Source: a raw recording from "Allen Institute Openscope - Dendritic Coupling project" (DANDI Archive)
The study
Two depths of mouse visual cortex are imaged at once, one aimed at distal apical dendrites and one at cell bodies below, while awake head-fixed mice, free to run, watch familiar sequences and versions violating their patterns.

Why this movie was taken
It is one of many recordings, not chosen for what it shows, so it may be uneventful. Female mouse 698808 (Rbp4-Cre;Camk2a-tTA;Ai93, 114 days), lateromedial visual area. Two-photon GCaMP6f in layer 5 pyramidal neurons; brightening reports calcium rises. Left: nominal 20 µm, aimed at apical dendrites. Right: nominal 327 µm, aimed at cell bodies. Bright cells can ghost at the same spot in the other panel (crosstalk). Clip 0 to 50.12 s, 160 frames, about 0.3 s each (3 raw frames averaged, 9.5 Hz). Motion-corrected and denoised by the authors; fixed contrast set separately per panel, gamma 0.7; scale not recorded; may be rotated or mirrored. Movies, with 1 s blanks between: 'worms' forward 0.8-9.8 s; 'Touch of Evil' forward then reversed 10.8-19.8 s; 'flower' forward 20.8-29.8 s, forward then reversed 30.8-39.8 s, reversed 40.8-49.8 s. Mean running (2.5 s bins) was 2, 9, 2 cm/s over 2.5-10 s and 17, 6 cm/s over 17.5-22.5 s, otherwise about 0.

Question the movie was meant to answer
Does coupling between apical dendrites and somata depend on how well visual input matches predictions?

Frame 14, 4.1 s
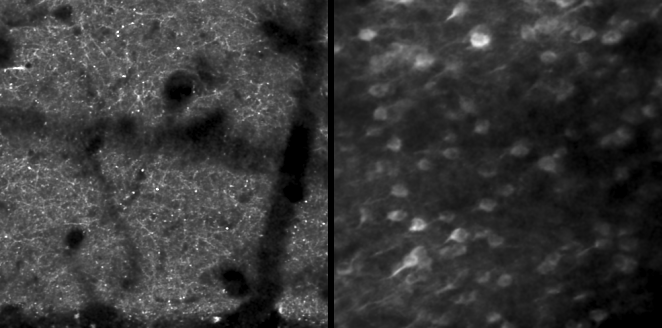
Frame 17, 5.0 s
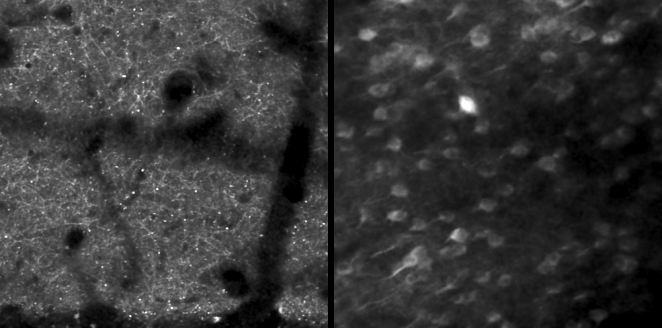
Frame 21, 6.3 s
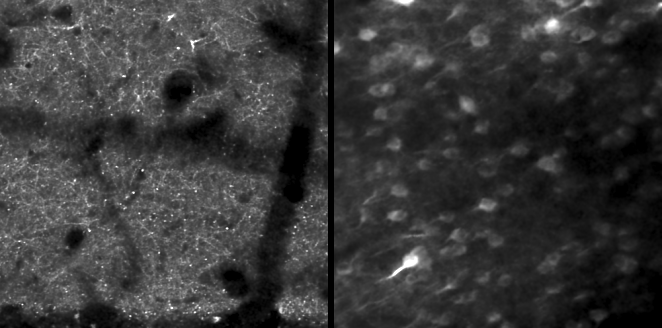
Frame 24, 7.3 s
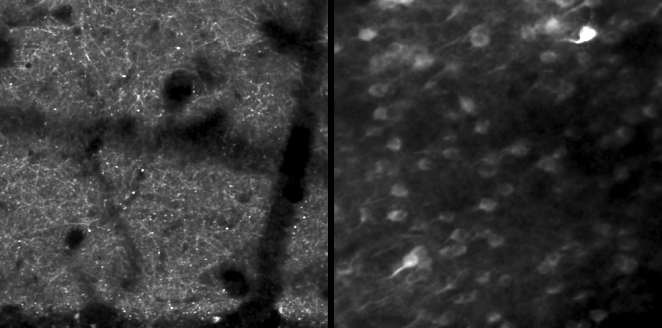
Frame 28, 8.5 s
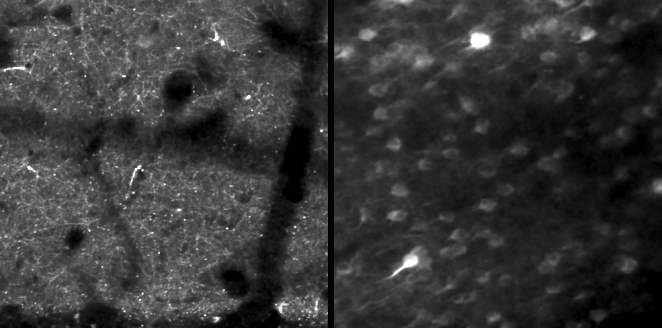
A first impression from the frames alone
Round soma and two tuft segments are active together in all three bouts and apart in none. Seen: the segments light with the round soma at 4.1, 8.5 and 20.8-21.1 s and at no other noted time, with no bright soma at their matching positions to suggest crosstalk. The soma's bouts differ in apparent strength, yet the pairing holds. Inference: probably one neuron's soma and tuft, although other somata rise at the same times and shared input is possible. If confirmed, it is an identified pair for the coupling question; all three bouts fall in forward movies.

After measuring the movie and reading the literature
A deep neuron fires with its likely top branches
In one 50-second clip a deep-layer nerve cell and two thin branches near the brain surface lit together in three of three bouts, and in a recording a week earlier one of those branches lit again in two of the same cell's three bouts, so that branch, and less surely the other, probably belongs to this cell.

The test that would settle this, following the dendrite down to its cell body, cannot be run on these data. What can be said rests on one soma, two segments and one mouse.

A large round layer 5 cell body has three large calcium bouts in 50 s. Two superficial dendrite pieces begin in the same frame in three of three, and show no event without it. Shifting the traces destroys the match, and only one of 64 deep peaks has all three onsets. The cell's optical ghost is visible but elsewhere, and motion is negligible. The observation is real. Correlation alone would not be enough: most other segments in the clip also find a well-correlated deep cell, usually on one or two events, and without the 8.5 s bout a second cell nearly equals this one for the branch (0.76 against 0.82).

The better evidence is a week earlier. Of 70 deep cells used as seeds, only the refound soma picks out superficial pixels in the outline of the aligned branch, and the overlay has the same shape. The branch lit in two of the soma's three bouts; the weaker bout left it dark, and one branch onset lacked the soma, probably because another cell's dendrite crosses there. Two days before the main clip, in a nominally shallower and poorly aligned plane, the branch lit in none of six bouts. The edge segment has no valid second-day test: faint pieces near its end lit in one of three and one of six bouts, and did not single out this soma clearly. I therefore accept the branch as probably this cell's, and the edge segment more weakly. 'Apart in none' holds for this clip only.

Processing could affect details. Three raw frames were averaged, so order within 0.3 s is invisible. The authors' denoising could smear or suppress events in time. Each plane comes from its own denoised file, so I infer that denoising alone would not create a link between planes; crosstalk would, and it was excluded. Clipping hides the soma's true amplitude. The 50 s excerpt, about 1% of the session, could make an occasional pairing look perfect, as the other days suggest.

The biology is ordinary. In reconstructed V1 layer 5 neurons, tuft events nearly always accompany the soma and about 40% of somatic events, mainly small, fail to arrive (PMC6974354). The misses here are in keeping with that, but mechanism was not tested, nor any dependence on prediction: the cell also fired in a reversed movie on another day. What is left is a candidate soma-branch pair, refound a week apart. Unequal strength of the two segments in one of three bouts is a lead only.

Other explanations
(1) Different neurons with shared input: about 0.15 for the branch, 0.3 for the edge. For: other somata join single bouts (345,53 at 27; 394,145 at 67), and without the 8.5 s bout the latter nearly equals the soma for the branch (0.76 against 0.82). Against: no other soma has all three onsets, and the branch match recurs a week later. (2) Crosstalk: under 0.02; ghost lies elsewhere. (3) Motion, focus or widespread brightening: under 0.03; shifts at most 0.15 px and the busiest deep frames 69-71, 39, 21, 19 are not segment onsets. (4) Dendritic events without the soma: not shown. In rec_15985733 the unpaired ROI events at frames 16 and 48-50 are mainly a crossing dendrite that follows another soma (542,16; r 0.89), but residual signal (core z 7 at 49) could not be fully separated. (5) Special to forward movies: not supported; two days earlier the soma also fired at 43.5 s in a reversed movie, and three bouts, 3 of 3 forward, cannot test it.

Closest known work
Nearest, opened: PMC6974354 (passages), single layer 5 neurons, soma/trunk/tuft GCaMP imaging in awake mouse V1. Same: nearly all tuft events accompany the soma; about 39-40% of somatic events, mainly small, do not reach the tuft; branch-specific events are rare and smallest. Different: sparse labelling, reconstructed cells, V1, semi-simultaneous planes. Left as new here: only one candidate pair in LM in a densely labelled mouse, its branch refound a week apart. PMC10860604 (passages opened): dendrites and somata tracked over days, not of the same neurons. PMC6821494 (not opened, abstract opening): most motor cortex dendritic transients coincide with global events. PMC13537764 (not opened): frontal tuft and soma signals.

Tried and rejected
Ran: seeded maps, 155 shifts, onset matching over 64 deep peaks, leave-one-bout-out, 10 comparison segments, 70-seed null in rec_15985733, crosstalk with the ghost as positive control, motion, saturation, local registration on two other days. Rejected: 'mid' (134,173) and 'top' (217,38) as further branches of this cell; both fit another soma better (345,53; r 0.96, 0.87). Rejected: branch-only events as decoupling (crossing dendrite). Rejected: segments leading the soma at frame 67 (92-100% of peak against 60%), since the soma is clipped and its kinetics differ. Not a test: the edge ROI null in rec_15985733 (registration r 0.09).

